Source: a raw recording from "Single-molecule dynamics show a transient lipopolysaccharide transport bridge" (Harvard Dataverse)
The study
The authors label one subunit at a time (LptA, B, C, D or E) of the machine that carries LPS from the inner to the outer membrane, and film it in bacteria (inferred to be live Escherichia coli) by TIRF, which lights only the cell side next to the coverslip. Fast movies are for tracking, slower ones for spot lifetimes.

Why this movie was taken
It is one of several recordings of labelled LptB (grey; cytoplasmic ATPase of the inner-membrane complex; tag and dye unknown) in cells given an inhibitor of LpxC, hence of LPS synthesis (inferred from file names; compound, dose and duration unknown), for comparison with untreated controls. One panel, no cell outlines, no stimulus during filming. 150 frames, 0.50 s apart, 0 to 74.8 s of a 200 s recording; 30.7 µm crop, 0.080 µm per pixel. Smoothed, static background subtracted, fixed contrast with saturation; no bleach or drift correction. Spots can also vanish by bleaching, blinking or leaving the lit zone; some may be dye on the glass. Brightness and spot counts cannot be compared between movies.

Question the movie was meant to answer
How long do LptB spots stay visible in place, and does blocking LPS synthesis affect this?

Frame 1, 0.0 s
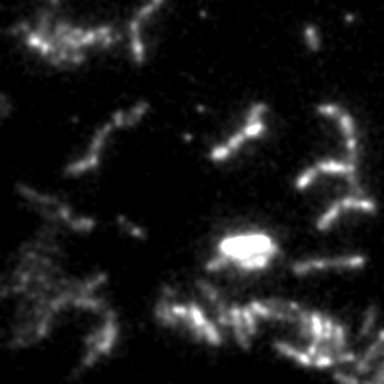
LptB is the cytoplasmic ATPase of the LPS exporter. In *E. coli*, earlier work shows that an LptB dimer, held at the inner membrane by LptF and LptG with LptC, uses ATP to pull LPS out of that membrane and push it along a periplasmic bridge of LptC, LptA and LptD to the LptD–LptE pore in the outer membrane. LptB built into such a bridge should be held in place, while an unbridged complex should diffuse in the inner membrane. LpxC catalyses the first committed step of LPS synthesis, so inhibiting it should starve the machine of cargo; the movie asks whether LptB's dwell time depends on that supply.

At the start, labelled LptB is spread along whole rod-shaped cells, single, in bent chains or packed in clumps, with brighter patches along many of them. The label is mostly too dense to resolve single complexes, so a patch may hold several molecules, and one frame cannot separate bridged from mobile LptB. Cells differ widely in signal, through labelling, LptB content or contact with the lit zone. One saturated body is probably a damaged, dye-filled cell or tight clump. Faint isolated dots between cells may be dye on the glass.

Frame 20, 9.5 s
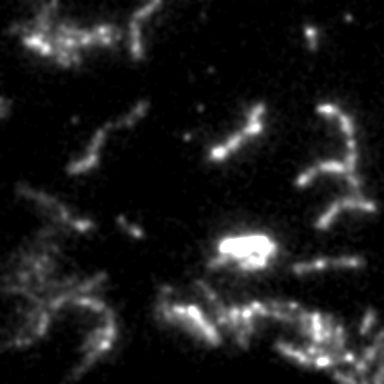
LptB redistributes within cells that stay in place, so the changing pattern reflects molecules rather than cell movement. In the straight cell beside the saturated body, the patch near the far end peaks around 5 s and is weaker by 9.5 s, while a patch just over a third of the way along stays in place but varies in strength. In the lowest bent cell, a bright patch on the limb that meets the long cell holds for 5.5 s, then drops by about a quarter in 0.5 s. Unbridged complexes diffusing in the inner membrane could do this: at rates typical of bacterial membrane proteins, they move a few tenths of a micrometre between frames. Bleaching, blinking and overlapping molecules could look the same, and a one-step drop fits them well.

Other patches persist, notably at one end and near the bend of the central chain, though these are bright enough to saturate, which hides some change. LptB held in bridges would stay like this, but so would a crowded site whose molecules keep exchanging, so persistence here is not a single-molecule dwell time. Most cells keep much of their label, so any bleaching is partial. One isolated dot between cells has almost vanished, which fits dye on the glass bleaching or detaching.

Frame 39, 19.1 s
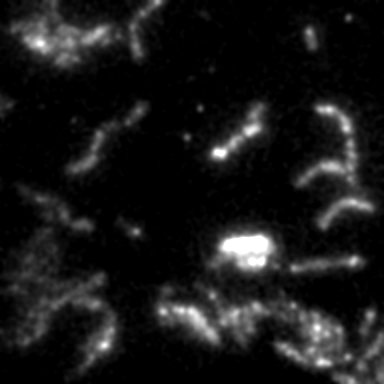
LptB leaves some sites while staying at others in the same cell. In the straight cell beside the saturated body, the patch just over a third of the way along, which had held its place over the first interval, is still strong at 12.6 s, fades by about 14 s and is gone by about 16 s. As it fades, a spot brightens within 0.5 s, at 14.1 s, near the end next to the saturated body and stays about 3 s. It lies 1.5 µm away, so it is probably another molecule. The far-end patch persists. The loss would fit a bridge coming apart and freeing its LptB complex to diffuse, but bleaching of one or a few dyes would look the same.

In the lowest bent cell, LptB gathers at the crest near 11 s, shifts about 0.4 µm along by 13 s, and then keeps a patch there to 19.1 s. Complexes are thus retained or keep exchanging at that spot rather than simply crossing it. The end patch of the central chain also remains. In other work, an LpxC inhibitor at a growth-arresting dose led to rapid loss of LptA and LptD (PMC8727689). If that has happened here, few bridges would be left and some long-lived LptB patches may not be bridges. Modest dimming in several cells suggests continuing bleaching.

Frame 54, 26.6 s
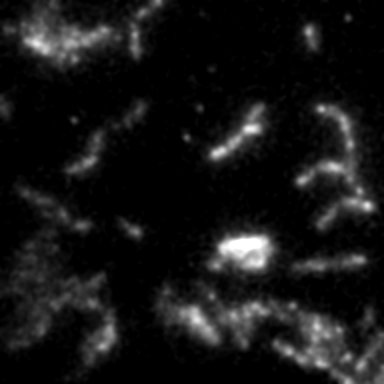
LptB returns to a site that it had left. In the straight cell beside the saturated body, the near-end patch is lost within 0.5 s, by 19.6 s, while weaker signal comes back just over a third of the way along, where a patch had faded by 16 s. That gap is roughly 2 µm, farther than a membrane complex is likely to diffuse in 0.5 s, so these are probably different molecules. The refilled site flickers and wanders by a few tenths of a micrometre to 26.6 s, fitting a loosely held, blinking LptB or repeated visits by mobile complexes. In the same half-second the far-end patch, persistent until now, drops by about a third and does not recover at that point; signal gathers instead about 0.5 µm nearer the tip from about 23 s. Release, or bleaching followed by a new arrival, could explain this.

In the lowest bent cell, the patch just beyond the crest holds to about 24 s. Signal rises on one limb near 23 s and, from about 25 s, on the opposite limb where a patch was lost at 6.0 s, as mobile LptB could produce. In the central chain the bend patch dims from about 18 s and is restored within 0.5 s at 22 s, which bleaching cannot do; the long-lived end patch weakens by 26.6 s.

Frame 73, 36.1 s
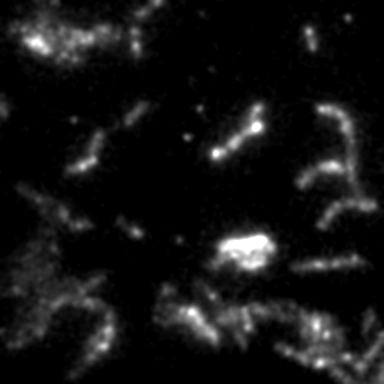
LptB drifts along the straight cell beside the saturated body, so a complex can be visible for seconds without being anchored. By about 28 s a second spot appears roughly 1.9 µm beyond the site a third of the way along, and over the next 8 s it slides about 0.5 µm back toward that site. LptB fixed in a bridge should not do this; a complex diffusing slowly in the inner membrane, at perhaps a few hundredths of a square micrometre per second, could. The site a third of the way along is strong to about 31 s, dark for about 2 s and filled again by 34 s, through blinking or another complex arriving.

In the central chain, the end patch that was weak at 26.6 s is strong again by about 30 s, and by 33 to 36 s both it and the bend patch are compact and bright. Bleaching alone cannot explain the dip, because bleached dye does not recover. Newly arriving LptB complexes or dyes leaving a dark state could both refill it, and either would make the site outlast a single continuous sighting of a molecule.

In the lowest bent cell, the limb signal drops in one step by 28.1 s and the patch beyond the crest is last clear near 29 s, leaving an even signal. Held and mobile pools thus probably coexist despite the inhibitor.

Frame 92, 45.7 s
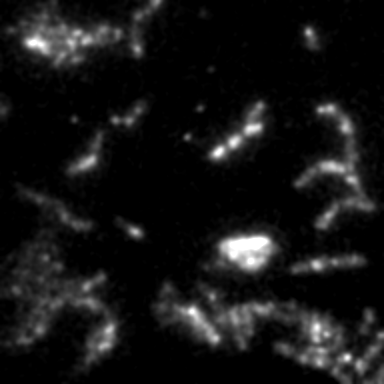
LptB keeps filling and leaving a limited set of sites. In the straight cell, the site a third of the way along is strong to about 40 s, weakens from 41 to 44 s while signal rises at the near tip, and strengthens again by 45.7 s. The drifting spot farther along is lost by about 37 s, is seen again from 41 to 43.5 s close to where it faded, and flickers weakly after that. Such gaps could be one blinking LptB or successive complexes visiting a favoured spot, so a tracker could count either as several short dwells.

In the lowest bent cell, a focus where it meets the long cell comes on within 0.5 s at 39.2 s and goes off within 0.5 s at 43.7 s. This is one of the cleaner single sightings in the movie: about 4.5 s in one place, fitting brief capture and release, although a dye switching on and then bleaching would look the same. In the central chain, LptB builds up between the two older patches from about 41 s, while the bend patch loses its compact peak.

Two isolated dots, probably dye on the glass, vanish. One had lasted from the start and goes in a single step near 43.5 s; the other is seen for only about 1 s near 36 s. Others persist throughout, so some dyes outlast these changes, though bleaching still limits individual dwells.

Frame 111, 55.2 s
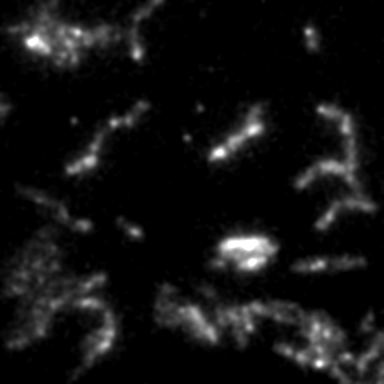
LptB slides along the straight cell while more stays near a favoured site. The farther spot moves about 0.9 µm toward the far end between 45.7 and 48.7 s, in small steps that can be followed from frame to frame, and fades by about 51 s. A complex running along the inner membrane at roughly 0.1 µm² per second would do this; one anchored in a bridge would not, and a run of steps makes unrelated molecules lighting up in turn less likely. The spot a third of the way along persists, wandering by only a few tenths of a micrometre, as expected of a loosely confined complex or several overlapping ones.

In the central chain, the middle patch falls within about 0.5 s, near 46.5 s, while the end patch strengthens by about 52 s and the bend patch regains its compact peak by 53.7 s. LptB freed from the middle may feed its neighbours, though the delay of several seconds and possible blinking leave that open.

In the chain to its left, signal fills the gap between two cells by about 52 s. Mobile LptB entering that membrane, or the cell settling into the lit zone, could explain it.

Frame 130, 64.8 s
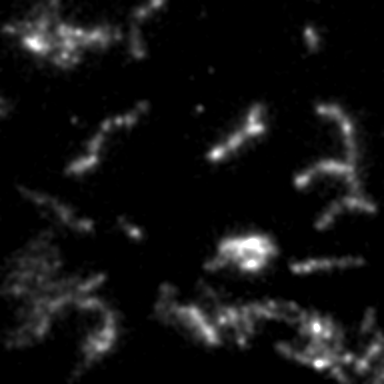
LptB comes off its longest-watched site in the straight cell and gathers nearer the near tip. The spot a third of the way along is lost within 1.5 s, by 56.7 s, leaving an even signal. At 58.7 s a spot almost as bright appears about 1 µm closer to the near tip and within 2 s lies about 0.4 µm back toward the old site, where weaker signal also returns near 60 s. From 63 s LptB builds up at the near tip and at a second point less than 1 µm from it. Release followed by recapture of mobile complexes would fit, but so would blinking. Either way, the site's long history is a series of separate visible periods, and does not establish one long dwell.

In the packed cells below it, LptB keeps occupying one small region and strengthens there to a compact peak by 63.8 to 64.8 s, as if complexes were joining a favoured site. In the central chain, the end and bend patches stay strong to about 62 s, then both weaken slightly as signal rises a little at the base of the short arm; redistribution is plausible if the membrane is continuous there, and bleaching could add to it.

One isolated dot between cells vanishes near 58 s, probably dye bleaching or detaching.

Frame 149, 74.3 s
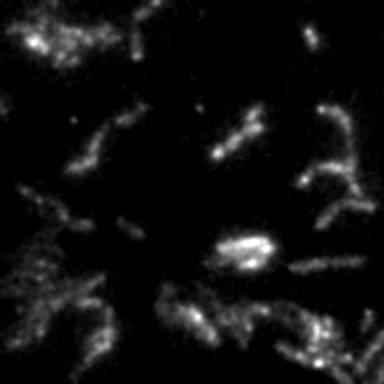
LptB leaves some patches abruptly and comes back to others within seconds. The short isolated cell left of the saturated body, whose one end has been bright since the start, loses about a third or more of that signal within 0.5 s at 67.8 s and stays mostly dim to 74.3 s. So even this end patch probably rested on a few dyes, lost by bleaching, blinking or release. In the packed cells, the peak holds to about 67.3 s, is largely dispersed by 68.3 s and is compact again by 70.3 s, then becomes an elongated group by 72.8 s, so several complexes probably pass through this crowded region. A second peak, lower in the same cluster, fluctuates but persists, as held LptB or steady exchange would produce.

In the straight cell, two or three spots show together at 65.8 to 66.8 s, the signal evens out by 67.8 s, and a spot then reappears a third of the way along, clearest at 71.3 to 71.8 s and nearly gone by 74.3 s. Repeated reuse suggests a favoured place, perhaps a bridge site, though a blinking dye on one held complex would do the same. In the lowest bent cell, a focus near the tip stays from about 68 to 73 s. In the chain left of the central one, the filled gap reopens by about 71 s.

The central chain's end patch remains but is weaker. Long-lived LptB sites and mobile LptB thus still coexist; these frames alone cannot show whether blocking LPS synthesis shortens dwells.

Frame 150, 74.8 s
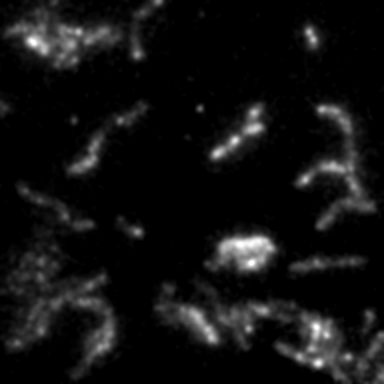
LptB shows no clear lasting change over this single 0.5 s step, so the differences are best read as flicker. The central chain keeps its end, middle and bend patches, and the brightest foci in the packed cells stay in place, as held complexes or crowded, exchanging sites would. In the straight cell, a weak spot is again just visible a third of the way along, too faint to count as another return. The largest gain is at the end of the short isolated cell, which lost its patch at 67.8 s and brightens again here. That could be LptB arriving or a dye leaving a dark state; one frame cannot show whether it lasts.

The formerly saturated body, now dimmer, shows a bright edge and a separate focus whose pattern shifts between frames. This makes a uniformly dye-filled cell less likely than a tight clump with membrane-associated label. LptB is still in patches after 75 s, but patch survival is not molecular dwell time, so any inhibitor effect needs single-spot tracks, a bleaching correction and untreated cells.

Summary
LptB is the ATPase that powers LPS export. From other work, complexes joined to an LptA bridge should be held in place, and unbridged ones should diffuse in the inner membrane. Here LptB kept changing its pattern inside nearly stationary rods and chains. In the straight cell, a site just over a third of the way along held a patch from 0.0 s, lost it by about 16 s, and then filled and emptied repeatedly (26.6, 36.1, 45.7, 71.3 s), with a clear loss by 56.7 s. In the same cell a second spot moved: it slid about 0.5 µm between 28 and 36 s, and about 0.9 µm the other way between 45.7 and 48.7 s, as unanchored LptB would. The central chain's end patch dipped at 26.6 s, recovered by 30 s and was still there at 74.8 s. In the lowest bent cell, a patch gathered near 11 s stayed beside the crest to about 24 s, while later foci came and went in single steps. A held and a mobile pool probably coexist, though blinking could mimic much of this. The cells lost roughly a third of their signal, probably mostly to bleaching, without losing the pattern.

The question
The movie answers the first part partly and the second not at all. LptB signal can stay at one place for seconds to about fifteen seconds (lowest bent cell, 39.2 to 43.7 s and about 13 to 24 s), and some patches recur over the whole 75 s (central chain end). The straight cell shows how a site's history breaks into separate visible periods: present at 45.7 s, absent at 56.7 s, back at 71.3 s and nearly gone at 74.3 s. Crowding, blinking and bleaching mean these are not molecular dwell times. Two untreated movies taken the same way also show steady patches beside wandering spots, and lose a similar share of signal, so this mixture is not peculiar to treated cells. Coarse spot sightings there had medians of 2 s, against 2.5 to 3 s in four treated movies; crowding and differences between fields make that too weak to call an effect or its absence. In other work, LpxC inhibition led to loss of LptA and LptD (PMC8727689), so the drug could act by removing bridges as well as cargo. Deciding this needs sparse single-spot tracks, bleaching controls and a known dose.

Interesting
1. LptB keeps one end of the short isolated cell left of the saturated body bright to 67.3 s, loses much of it in one 0.5 s step at 67.8 s, and brightens there again at 74.8 s. This could be polar retention of a few molecules, or a blinking dye on one. Confidence is high for the step, low for the cause. Test with a second, more stable dye, pole-age lineages and a diffusing inner-membrane control protein.

2. LptB in the central chain forms three patches about 1.5 to 2.1 µm apart (45.7 and 74.8 s). They could mark poles, division sites or membrane overlap. Confidence is moderate for the spacing in this one chain, low for the meaning. Test by co-imaging FtsZ and cell outlines across many chains.

3. The left chain's LptB signal is continuous at 0.0 s, broken at 45.7 s, rejoined from about 52 s and broken again by 74.3 s. Mobile LptB may have left and re-entered that stretch, or the cell may have moved into and out of the lit zone. Confidence is moderate for the change, low for the cause. Test with simultaneous membrane-dye TIRF and local photobleaching.

